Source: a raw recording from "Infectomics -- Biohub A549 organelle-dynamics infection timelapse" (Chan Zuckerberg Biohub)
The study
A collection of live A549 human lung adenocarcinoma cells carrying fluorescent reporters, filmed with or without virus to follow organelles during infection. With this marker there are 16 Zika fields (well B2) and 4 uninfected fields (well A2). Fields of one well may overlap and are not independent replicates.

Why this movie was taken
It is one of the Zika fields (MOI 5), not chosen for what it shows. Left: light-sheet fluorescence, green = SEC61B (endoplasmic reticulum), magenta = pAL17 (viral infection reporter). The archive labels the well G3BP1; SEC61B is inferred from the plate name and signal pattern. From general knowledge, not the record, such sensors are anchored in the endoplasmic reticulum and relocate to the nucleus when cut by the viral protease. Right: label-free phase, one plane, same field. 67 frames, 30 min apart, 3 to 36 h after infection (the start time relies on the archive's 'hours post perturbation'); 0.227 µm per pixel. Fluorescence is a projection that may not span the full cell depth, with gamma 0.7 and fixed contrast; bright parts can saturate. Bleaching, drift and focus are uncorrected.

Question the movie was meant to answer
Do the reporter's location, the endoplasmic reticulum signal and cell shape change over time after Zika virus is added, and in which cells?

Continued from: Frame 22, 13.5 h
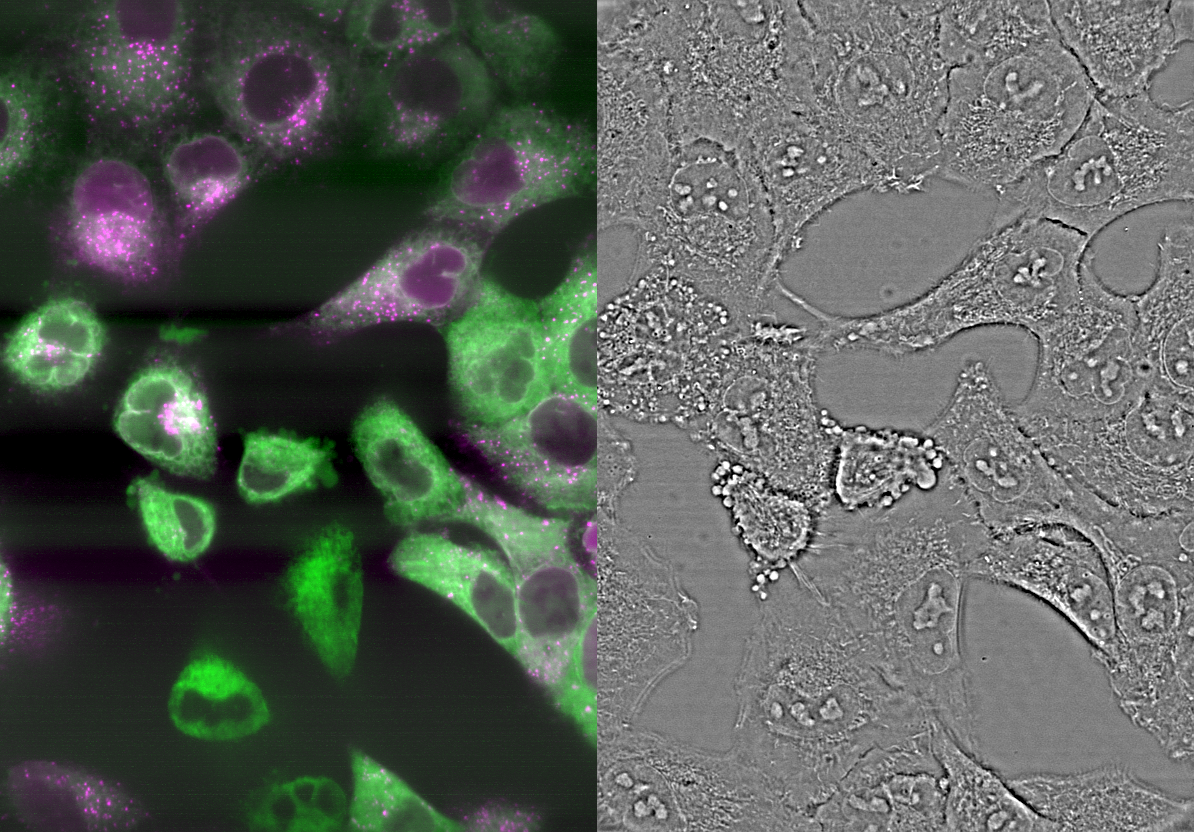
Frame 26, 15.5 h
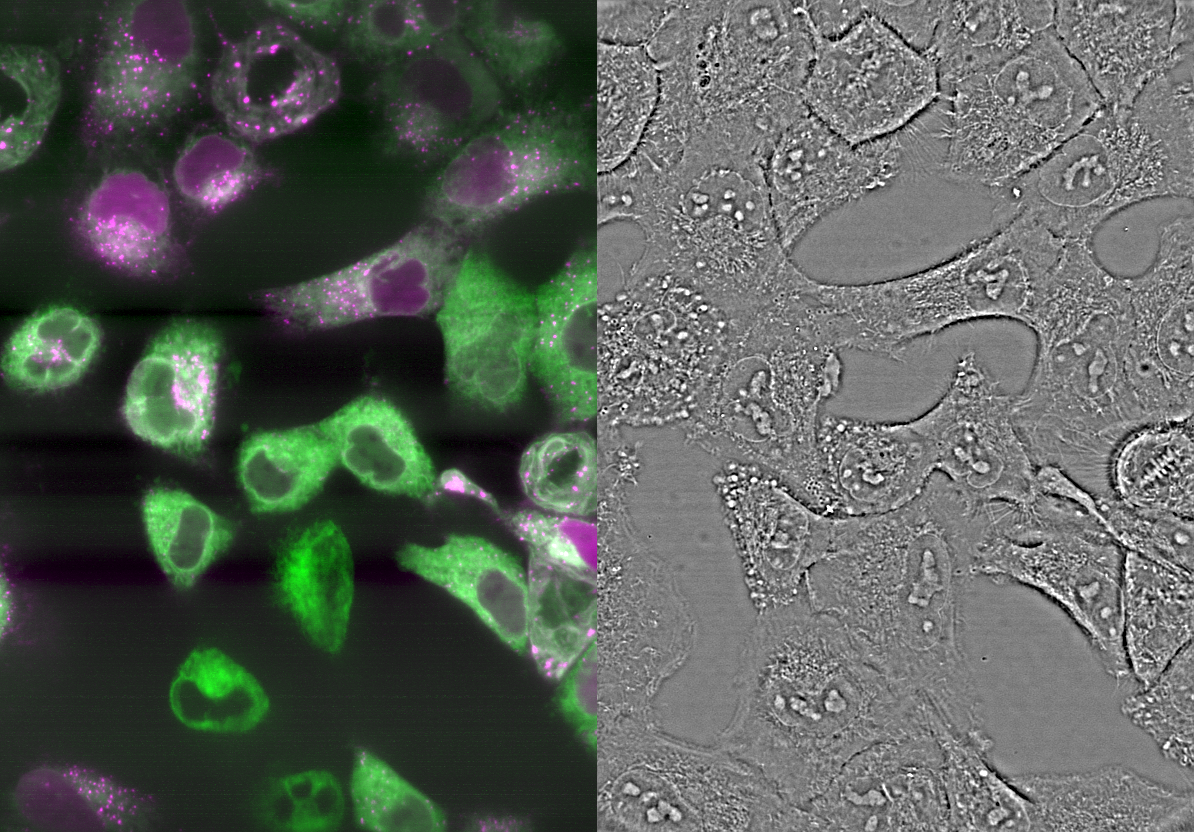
The upper-left daughters show the first convincing infection switch. From 14.0 h nuclear pAL17 climbs in both, and by 15.5 h it has about doubled in one and risen by about half in the other within two hours. Their envelopes re-formed many hours earlier, and nuclei in uninfected fields show no such rise, so continuing cleavage and import is more likely than trapping at division. An edge cell comes into view from 14.0 h with still stronger nuclear pAL17, but its onset was not captured.

Division goes on alongside this. The pAL17-punctate cell beside the bilobed cell is in interphase at 14.5 h. By 15.0 h it has contracted around a dark centre, and by 15.5 h it is round, with ER in curved sheets and a barred band in phase that is probably the metaphase plate. The upper central cell, one at the field edge near the upper-left daughters and the one below the rounding cell also have irregular dark centres by 15.5 h. The last had a visibly folded nucleus at 15.0 h, probably prophase.

The SEC61B-rich daughters respread and largely lose their blebs, making lasting viral injury less likely.

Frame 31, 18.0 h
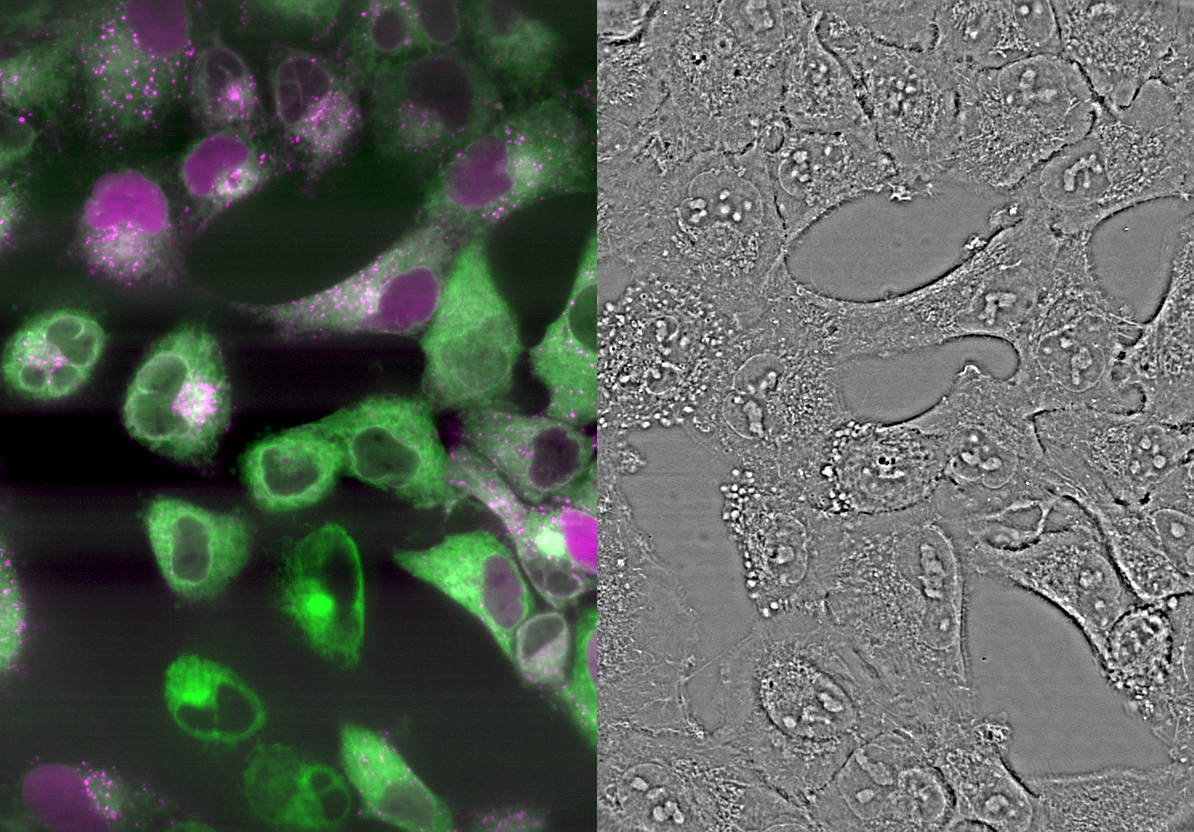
Zika's ER takeover is now plausible in individual cells. In the pAL17-poor cell near the centre, SEC61B gathers beside the nucleus from 16.0 h and condenses into a sharp, persistent mass by 17.0–18.0 h. The pAL17-poor cell below it holds a similarly dense mass against an indented nucleus. I earlier favoured polarity there; a viral replication compartment, which in other Zika-infected cells collapses ER beside the nucleus, now looks at least as likely. The edge cell supports this by combining strong nuclear pAL17 with a bright juxtanuclear SEC61B patch, though neither signal proves infection alone.

All three mitotic cells divide: the one beside the bilobed cell is blebbing through cytokinesis by 16.0 h, the upper central one splits by 17.0 h and the third by 17.5 h. Daughter nuclei in view re-form without marked pAL17 enrichment, so division alone does not routinely load nuclei. Meanwhile nuclear pAL17 strengthens in the upper-left daughters, further favouring ongoing cleavage. The spindly sister's nucleus unfolds by 17.0 h while retaining reporter.

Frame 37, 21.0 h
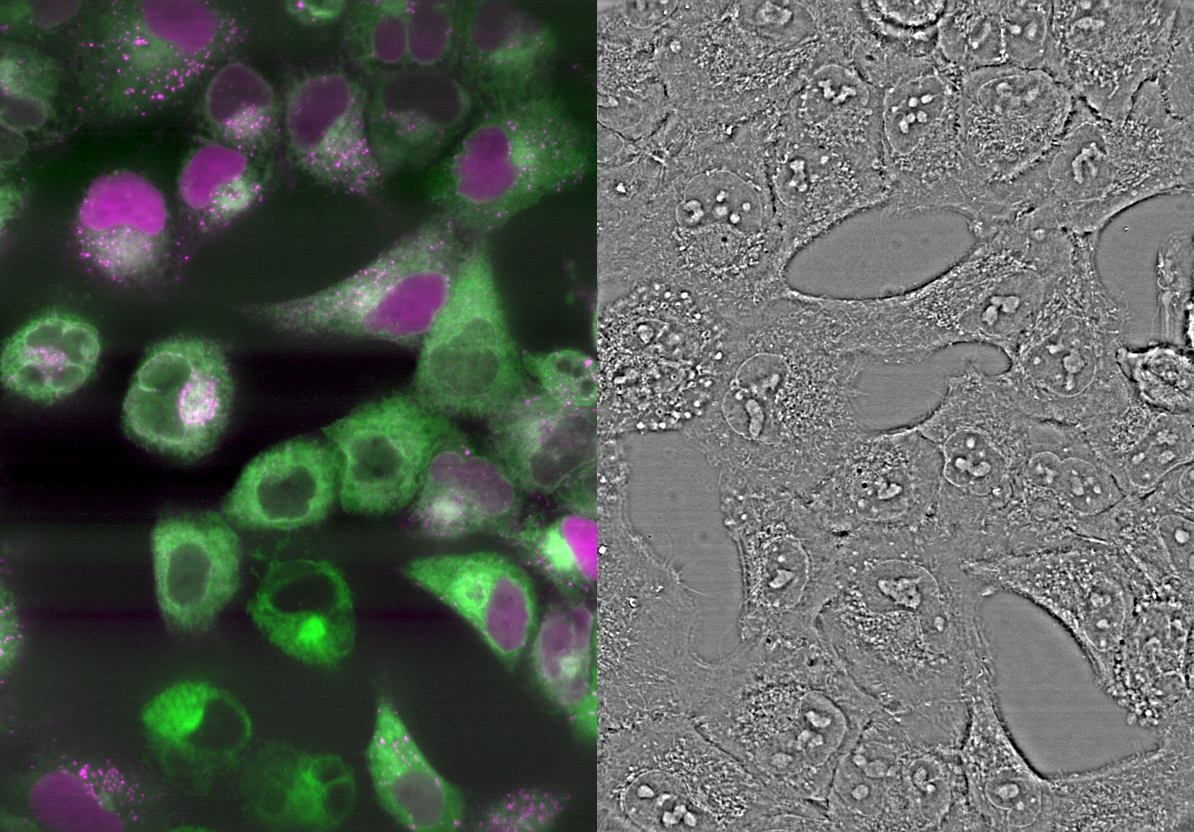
The pAL17 switch is spreading to more cells, as expected if viral protease is accumulating in each on its own schedule. The two punctate upper cells, daughters of the upper central division, have largely dark nuclei at 18.0 h that fill with smooth pAL17 by 21.0 h. This gain comes after their envelopes re-formed, favouring cleavage and import over trapping at division. The first sisters, steady for hours, now also rise, by about a third or more between 18 and 21 h. The wedge-shaped SEC61B-rich cell gains nuclear pAL17, as do the two daughters of the division below the edge cell, one of which has probably slid up beside it; the upper-left daughters grow brighter still. The two lobed cells keep abundant reporter beside their nuclei without an obvious switch, so they are probably uninfected or at an earlier stage.

In the central pAL17-poor cell, the dense ER mass survives as the nucleus notches around it and shifts position. Such stability makes transient polarity less likely, though aggregated SEC61B remains possible.

Two cells near the field edges round up, one then blebbing and changing shape, probably in division. Elsewhere, two SEC61B-bright cells lose most marginal refractile bodies and stay attached, consistent with recovery rather than death.

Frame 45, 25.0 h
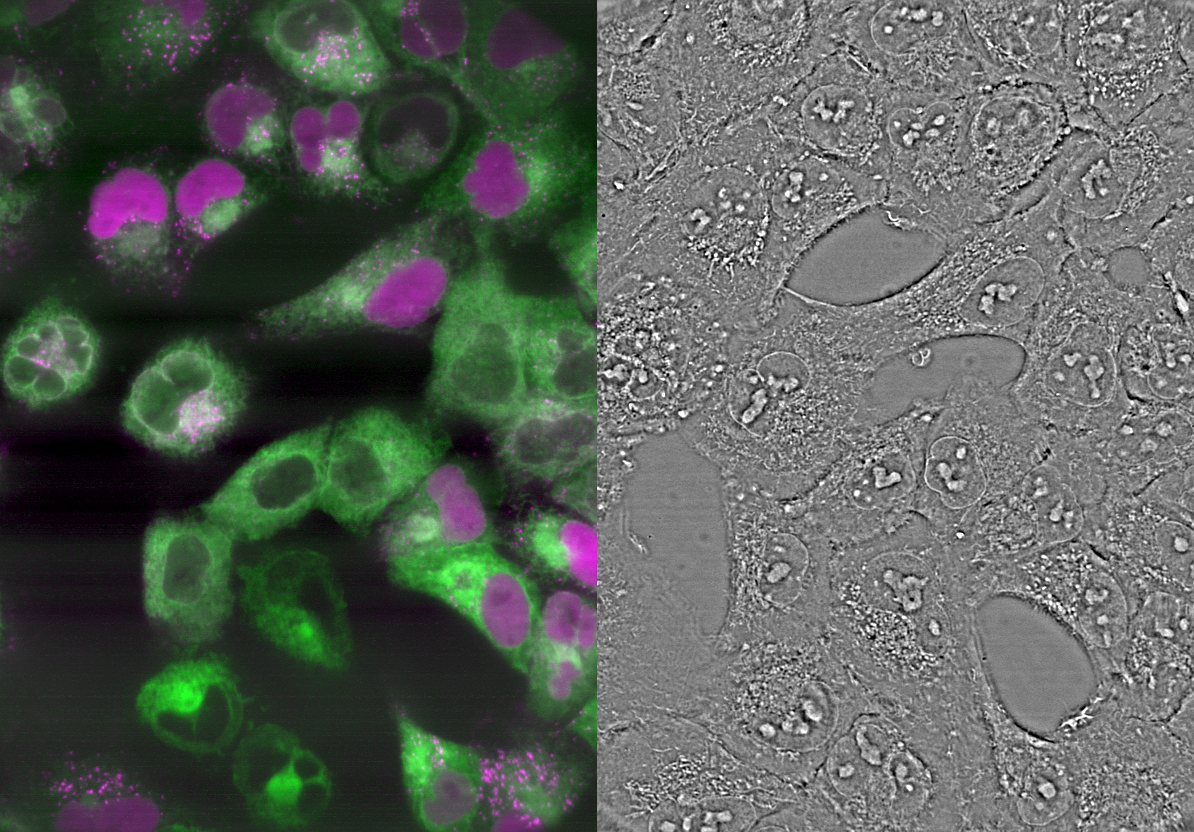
The pAL17 switch and ER reorganisation now coincide in more cells, strengthening the case for active viral protein production. Both upper punctate cells, the upper-left daughters, both first sisters and the cell beside the edge cell gain nuclear pAL17 gradually, as expected if protease keeps releasing reporter for import. In several of them SEC61B compacts beside the nucleus, which bends around it: one punctate cell's nucleus is clearly lobed by 24.5 h, and an upper-left daughter's is kidney-shaped. In other Zika-infected cells ER clusters merge into large compartments beside the nucleus [PMC10754076], and one growing here could indent it. Lobing alone stays a poor marker: the two originally lobed cells still have pAL17-poor nuclei.

Among the pAL17-poor cells, the lowest condenses diffuse SEC61B into a sharp mass between nuclear lobes by 24.5 h. The central cell's mass instead shrinks and dims, so my earlier emphasis on its stability was too strong; ER dispersal, reporter loss or a focus change could explain it. The cell remains attached, and no death is evident.

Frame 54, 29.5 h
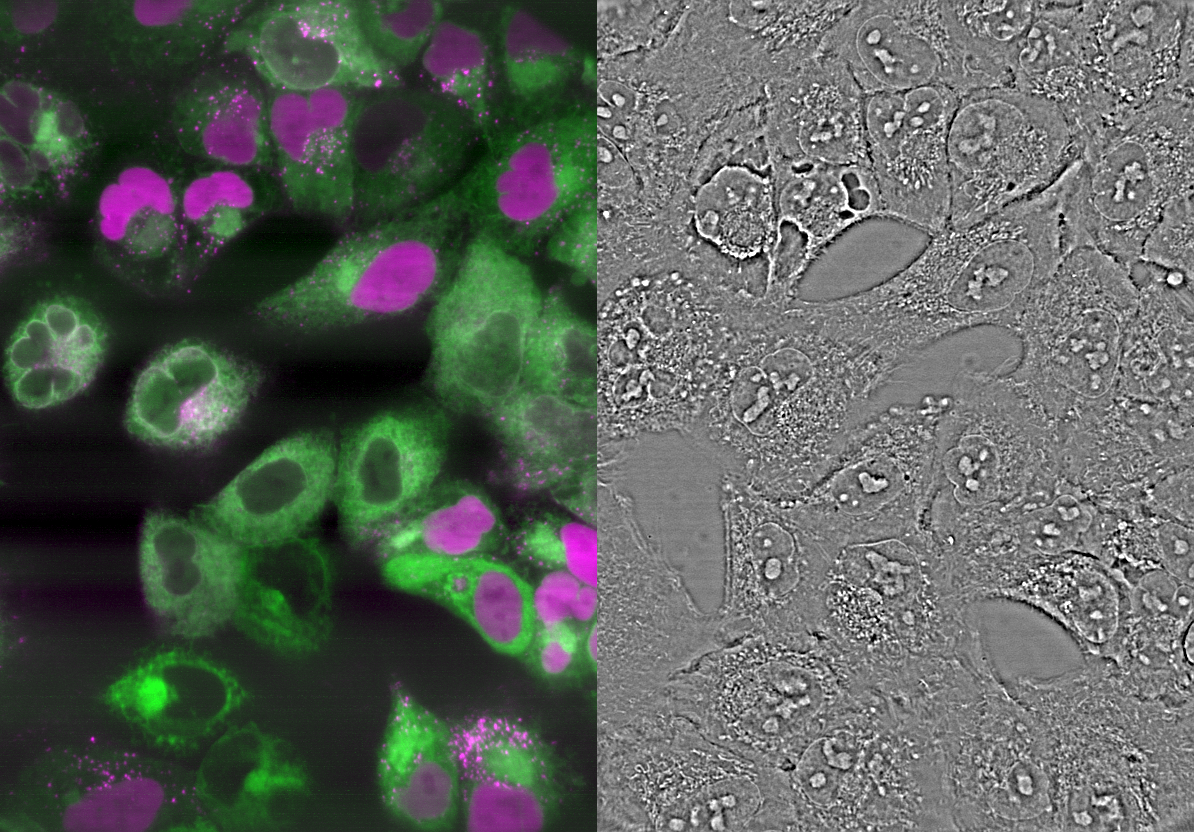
Cell injury now appears in two strongly switched cells: both upper-left daughters, whose nuclei are rich in pAL17, begin to contract. Their edges roughen by 27.5 h, gaps open by 28.0 h, and by 29.0-29.5 h they are pulled in behind sharp, refractile borders. pAL17 stays confined to clearly bounded, lobed nuclei, so this is not mitotic rounding, and the nuclear envelopes are probably still intact. Late viral damage is likely, but death is not established, because both cells remain attached. Reporter level alone does not set the timing: the edge cell holds even more nuclear pAL17 without a comparable retraction in view.

The wedge-shaped cell follows a milder course, drawing its ER into a smooth, dense body around its pAL17-filled nucleus. The cell beside the edge cell turns its nucleus and gains more pAL17.

Among pAL17-poor cells, one tightens its ER into a compact ball by 28.0 h, and by 29.0 h the ER left around its nucleus is beaded with small bright bodies, an early sign that the network is breaking up. The lowest cell's sharp mass loosens into streaks, so condensation there was not one-way. The two lobed cells and three SEC61B-rich neighbours keep pAL17-poor nuclei and show no comparable retraction.

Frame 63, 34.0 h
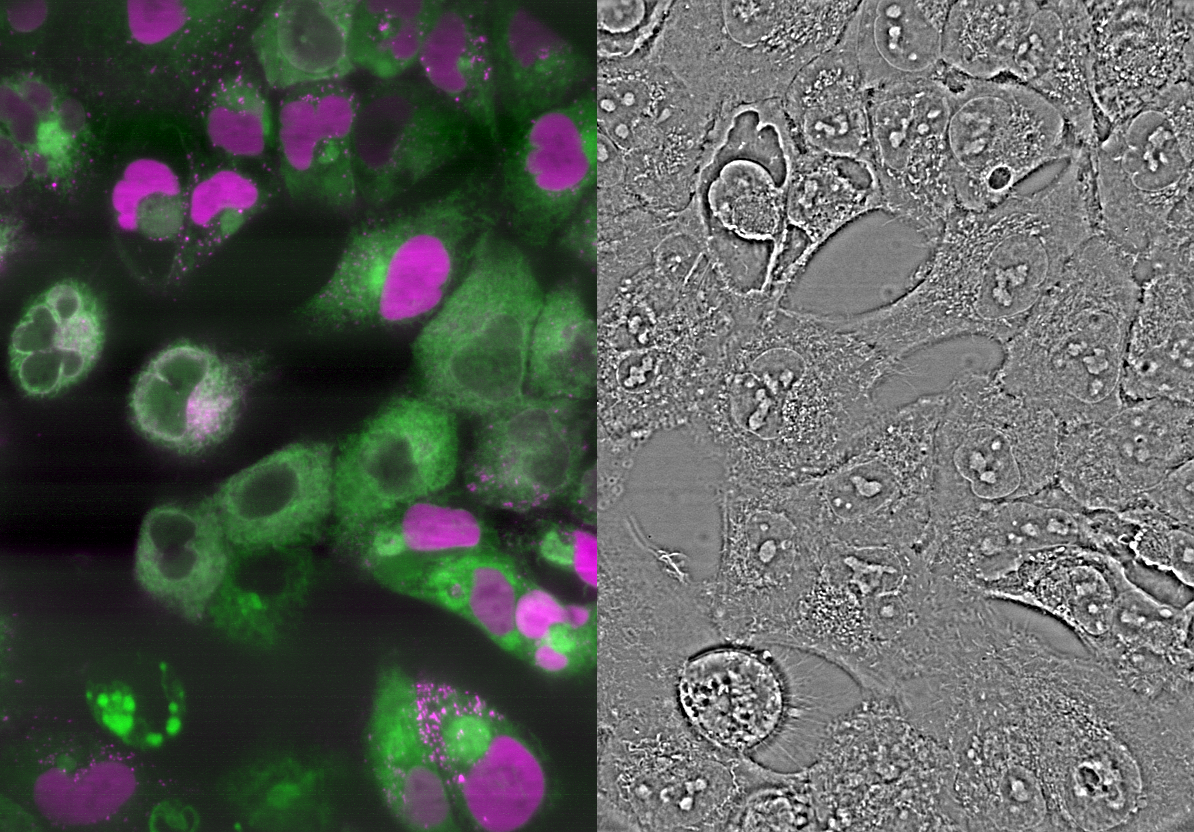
The most abrupt injury now strikes a pAL17-poor cell: the one that had tightened its ER into a ball is probably dying. At 31.0 h it is still spread, with SEC61B ringing its nucleus. By 32.0 h the ER has broken into bright globules around the ball and the cell's edge is already drawing in; by 32.5 h it is compact and sharply refractile. At 34.0 h it is a sphere full of vacuole-like bodies, still held by retraction fibres. Mitosis usually gives curved ER sheets instead. Zika causes death with ER-derived vacuoles in other cells [PMC9555206], but this cell's weak reporter cannot confirm infection.

Slower injury spreads among switched cells. Around the edge cell and its strongly switched neighbours, refractile gaps open from about 30.5 h and widen by 34.0 h, as they did around the upper-left daughters. The more injured of those daughters contracts further, yet its pAL17 stays nuclear beside a compact ER mass. Near the lower edge, another strongly switched cell gathers diffuse ER into a rounded juxtanuclear mass. The two lobed cells still have pAL17-poor nuclei and remain spread.

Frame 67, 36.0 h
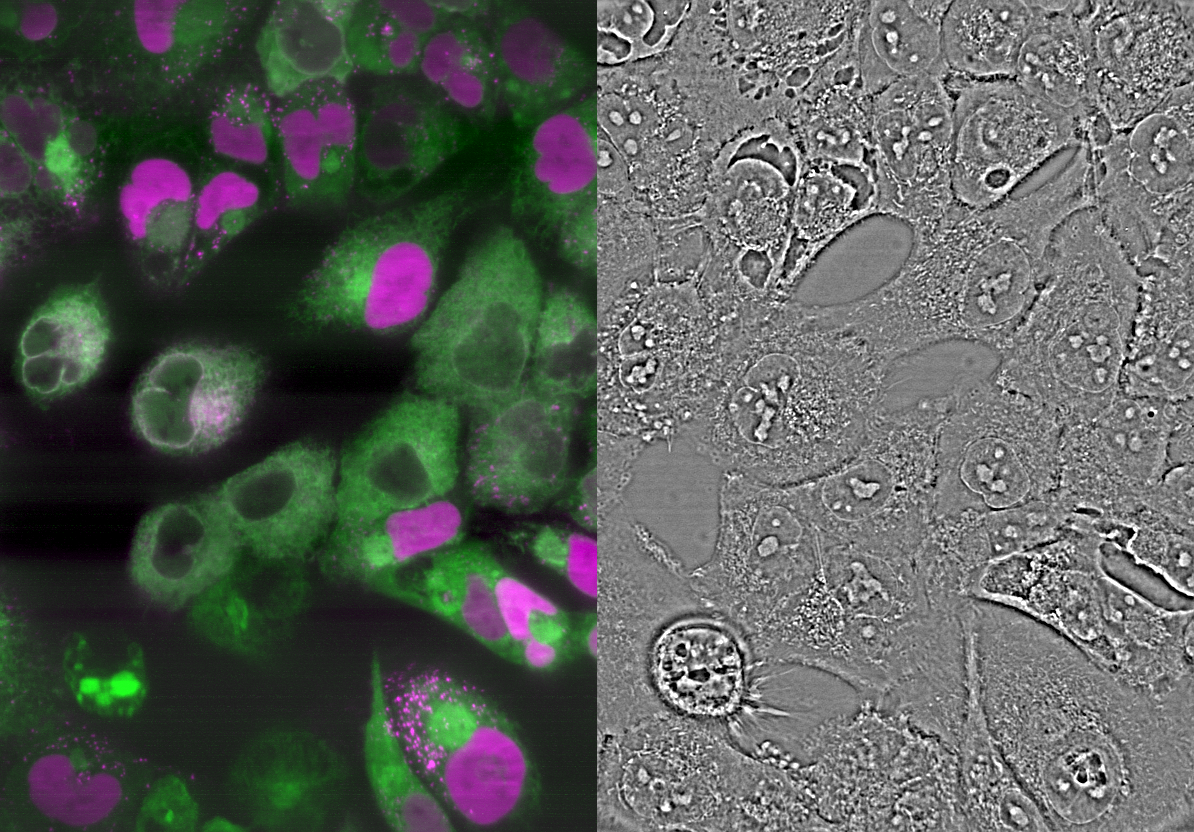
The dying pAL17-poor cell has not divided two hours later. That alone is weak evidence, because a cell in an uninfected field stays round and undivided for longer; the stronger sign is its ER. SEC61B globules merge into a few large bodies by 36.0 h, as expected if fragmented ER fuses or aggregates, instead of forming mitotic sheets. The cell stays round, vacuolated and tethered by retraction fibres, with no visible lysis.

Injury remains slow in the switched cells: gaps persist around the upper-left daughters and widen among the edge cell, its neighbours and the wedge-shaped cell, but pAL17 stays within bounded nuclei, suggesting intact envelopes. Near the lower edge, the strongly switched cell keeps its rounded ER mass, while its SEC61B-rich neighbour narrows to a spike, through retraction or crowding.

The two lobed cells and the three SEC61B-rich cells keep pAL17-poor nuclei and stay spread. By the end, many cells have switched and some show compact ER, but only two groups are clearly retracting. This fits asynchronous infection with damage lagging behind protease activity. Three uninfected fields over the same hours show no comparable nuclear switch, which ties the switch to the virus well, though they come from a single well and infection was not stained.

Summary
In similar sensors, flavivirus protease frees an ER-anchored reporter to enter the nucleus [PMC9640912], while Zika concentrates ER into compartments beside it [PMC10754076]. At 3 h most pAL17 was cytoplasmic and punctate; a faint nuclear signal matched that in uninfected cells. Cells kept dividing, with completed divisions near 5, 6, 13 and 16-17.5 h, and daughters kept about their parent's nuclear level, so division alone does not load nuclei. From 14 h the upper-left daughters gained nuclear pAL17, reaching at least four times their 10-12 h level by 31.5 h. The first sisters followed from about 18 h, and others by 21-25 h. This staggered rise fits protease accumulating on each cell's own schedule. From 16-25 h, SEC61B also compacted beside nuclei, often in a nuclear notch, plausibly a viral ER compartment, though some masses dispersed again. The upper-left daughters retracted from about 28 h and a second switched group from about 30.5 h, with nuclear pAL17 still bounded. One pAL17-poor cell fragmented its ER by 32 h and was round and vacuolated by 34-36 h, probably dying.

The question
Largely yes. pAL17 location changes clearly: mostly cytoplasmic at 3 h, strongly nuclear in the upper-left daughters, both first sisters, the upper punctate cells and several right and lower cells at 25 and 36 h. Many of these also gather SEC61B beside the nucleus. Three uninfected fields show no such switch: their faint nuclear signal stays low or fades. Large dense ER masses are also rare there, though one small pAL17-poor cell held a compact SEC61B spot. Shape changes are fewer: slow retraction in two switched groups and rounding of the pAL17-poor cell. The lobed pair keeps cytoplasmic reporter and pAL17-poor nuclei throughout; SEC61B-rich cells with little reporter cannot be judged. Early rounding was mitosis. The virus is therefore the likely cause of the switch, but only one well per condition was compared, and no viral stain identifies which cells are infected.

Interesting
1. Sister cells switch together. The upper-left daughters, the first sisters, the upper punctate pair and probably the daughters of the division below the edge cell each fill their nuclei over similar periods, while the pairs differ by hours. Infection before division, or shared reporter level and host state, could synchronise them. Moderately sure. Compare switch times in tracked sisters and unrelated neighbours, with viral RNA staining.

2. The lobed, granular pair resists the switch. These cells carry abundant pAL17, lose many refractile bodies and remain spread at 36 h. They could be uninfected, restrict replication or hold uncleavable reporter in lysosomes. Sure of the pattern, not the cause. Stain for NS3, double-stranded RNA and lysosomes, and express protease directly.

3. Death and the switch differ in timing. The pAL17-poor cell forms an ER ball, then globules and vacuoles, within hours, while strongly switched cells here only retract. In another Zika field a strongly switched cell does round up and fill with vacuoles, so the pAL17-poor cell may be an infected cell that cannot report it; SEC61B overload is the alternative. Death is likely; its cause is uncertain. Stain for viral protein, add death markers and caspase inhibitors, and compare uninfected cells matched for SEC61B.

